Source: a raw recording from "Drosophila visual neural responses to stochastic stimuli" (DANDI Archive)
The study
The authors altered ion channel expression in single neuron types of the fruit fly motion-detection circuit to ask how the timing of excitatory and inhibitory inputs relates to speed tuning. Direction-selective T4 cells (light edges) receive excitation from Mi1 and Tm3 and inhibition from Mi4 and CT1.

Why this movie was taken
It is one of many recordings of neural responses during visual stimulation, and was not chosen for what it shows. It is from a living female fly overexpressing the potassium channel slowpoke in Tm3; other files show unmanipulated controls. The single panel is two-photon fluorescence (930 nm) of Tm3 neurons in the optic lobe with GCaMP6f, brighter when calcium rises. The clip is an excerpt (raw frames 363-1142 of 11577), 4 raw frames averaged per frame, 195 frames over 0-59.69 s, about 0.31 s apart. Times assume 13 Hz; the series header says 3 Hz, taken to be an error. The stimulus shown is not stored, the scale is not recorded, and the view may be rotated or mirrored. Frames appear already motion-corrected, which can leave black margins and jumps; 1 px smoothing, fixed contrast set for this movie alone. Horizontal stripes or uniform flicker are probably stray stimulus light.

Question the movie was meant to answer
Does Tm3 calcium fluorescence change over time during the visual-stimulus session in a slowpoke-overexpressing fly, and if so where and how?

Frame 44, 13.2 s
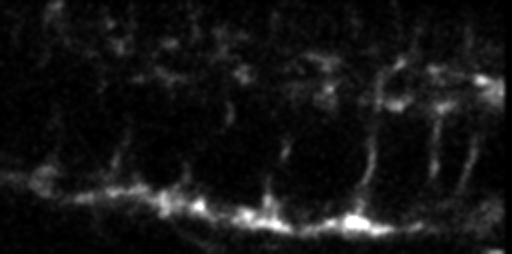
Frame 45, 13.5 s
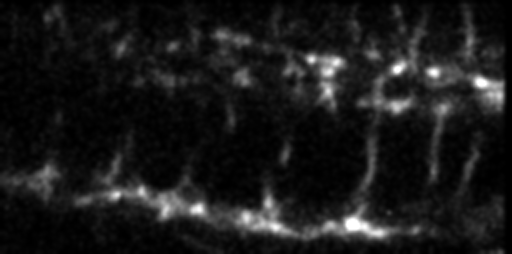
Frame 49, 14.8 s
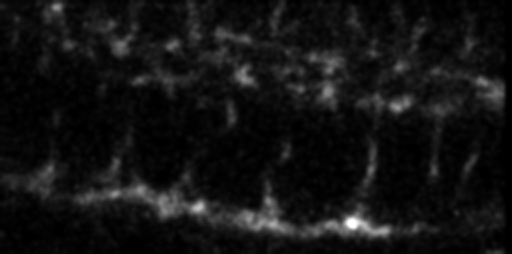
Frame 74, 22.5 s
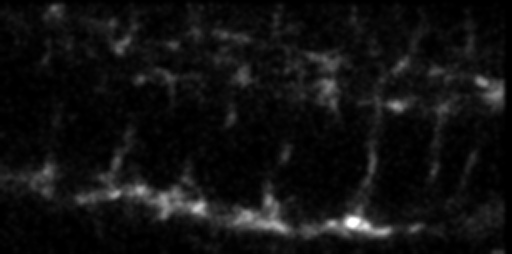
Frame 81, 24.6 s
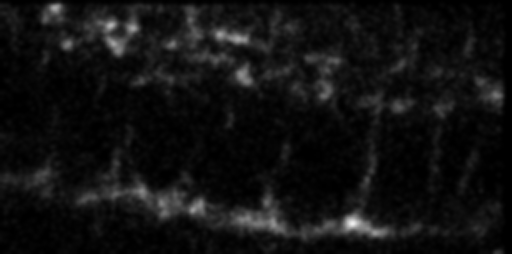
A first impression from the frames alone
Terminal-to-arbor timing changes sign between waves and goes with the speed of the arbor sweep. Seen: terminals lead the mid-array arbors by about 0.5 s in the waves at 13.2 and 52.3 s, lag by about 0.3 s at 25.2 s, and keep pace at 32.9 and 40.9 s. The two in-step waves cross the arbors slowly (about 0.9 s); the three with an offset cross faster (about 0.5-0.7 s). Inference: one constant-speed edge at different angles would give this pairing. Motion along the imaged row is slow to cross with no layer offset; oblique motion crosses the row faster and adds an offset whose sign depends on direction. A fixed conduction or calcium delay inside each Tm3 cell cannot do this. The layers would then view displaced points in space, so layer-to-layer latency here should not be read as Tm3 processing. Only five events sampled at 0.31 s support it.

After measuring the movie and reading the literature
Two layers probably see different places
In one fly's visual system, the deep layer of labelled Tm3 neurons lit up about half a second before the upper layer in two waves and about a third of a second after it in the one wave that ran the other way, which suggests that the two layers in this picture watch different spots in the world rather than pass on a signal with a fixed delay.

Tm3 neurons carry signals about brightening to the motion-detecting T4 cells. In this one fly, a section shows patchy arbors above and thin terminals below, and five calcium waves sweep along both between 13 and 53 s. The stimulus record, raw frames and any receptive-field map are unavailable, so the cause is inferred.

The observation is real. Terminals rise first in 7 of 7 positions along the row at 13 s and at 52 s (means -0.49 and -0.47 s) and last in 7 of 7 at 25 s (+0.34 s). At 33 s the sign is mixed; at 41 s terminals lead everywhere, but by only 0.10 s on average. Other thresholds, unregistered frames and cross-correlation agree. The three offset waves cross the arbors in 0.49 s, the other two in 1.06-1.08 s. Averaging raw frames could not produce this: in simulation at most 7 of 1000 trials had the wrong sign.

The 25 s wave runs opposite to those at 13 and 52 s at the same rate; 33 and 41 s are also opposed. A fixed delay would survive reversal, whereas a displacement in space changes sign. What survives is only 0.05-0.08 s. Three of three control flies, driven nearly synchronously, show under 0.015 s between layers, though they are other animals without slowpoke. Line-by-line scanning may account for much of the remainder: lower rows also appear slightly early in the controls.

So the layers probably report different points in visual space, most simply because the plane cuts obliquely across columns. Within the arbor band timing drifts with depth in the matching sense in all three offset waves, and most axons appear as fragments. Several measurements do not fit neatly. At 41 s arbor timing drifts with depth opposite to the small terminal lead, and part of the row drifts at 33 s. Terminal timing is nearly flat over the right half in the offset waves. A step fits as well as a gradient. The one near-complete axon changes timing along its length, which could be neighbouring blur or different inputs to the two ends of one cell. Constant speed is untested.

No other movie opened has sweeps, so the sign change rests on one fly, and nothing ties it to slowpoke. The source paper could not be opened. The nearest paper opened, a connectome study, already says Tm3 cells cannot be assigned to single columns. What is added is a practical caution for this recording: layer latency under moving stimuli should not be read as neuronal delay unless opposite directions are averaged.

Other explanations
1. One fixed delay inside Tm3 as the main cause: needs one sign; seen are both signs (2 waves lead, 1 lags by 0.3-0.5 s). About 3%. A small delay up to about 0.08 s in this slo fly is not excluded.
2. Direction-dependent timing of Tm3 terminals from local inputs: would also change sign with direction. Against: drift in the same sense inside the arbor band, 9 of 9 thirds. Not separable without receptive-field maps. About 8%.
3. Different receptive-field positions within one cell, or terminals belonging to other or laterally spreading labelled cells: favoured by the near-complete axon and by a step fitting as well as a gradient. Blur from neighbouring processes could mimic it. About 15%; this overlaps with the displacement reading and competes only with the oblique plane.
4. Motion, focus, averaging or excerpt artefact: unregistered frames give the same offsets, and averaging gives wrong sign in at most 7 of 1000. <3%.
5. Spontaneous waves: cannot be excluded without the stimulus record, but opposed and repeated waves at matched speed argue for a stimulus. About 5%.

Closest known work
Nearest opened: PMC5435463 (passages). EM of T4 inputs; Tm3 cells lie variably at column edges, cannot be assigned to single columns, and have wide M1/M5 collaterals; discusses the disputed Mi1-Tm3 spatial offset and about 15 ms timing difference. Same: Tm3 position must be separated from timing. Differs: anatomy, between cell types, no calcium. Left as new: a functional example, in one fly, of layer timing in one plane whose sign depends on sweep direction.
PMC13211874 (passages): moving edges in eight directions for C2 and C3, and noise-derived receptive fields for Mi1, C2, C3. Same: space and time measured separately. Differs: other cells; no layer comparison in a section in the passages read.
Not opened, search openings only: PMC3466426 and PMC5047565, PMC5582866; no layer offset mentioned there.
Memory only: Yang 2016, subcellular imaging of Mi1 and Tm3 by layer, not found by search; a lead, not a test.

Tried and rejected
Single fixed layer delay (both signs seen). Sampling, averaging and registration as cause. Step versus gradient in depth (not separable). Tracing one cell through both layers (weak, mixed with neuropil). Partial wave at 0.3 s not used because its rise is cut off. Sweeps in five other movies (none). Lag in slo movie other3 (r 0.19-0.28, unusable). Constant speed (underdetermined).

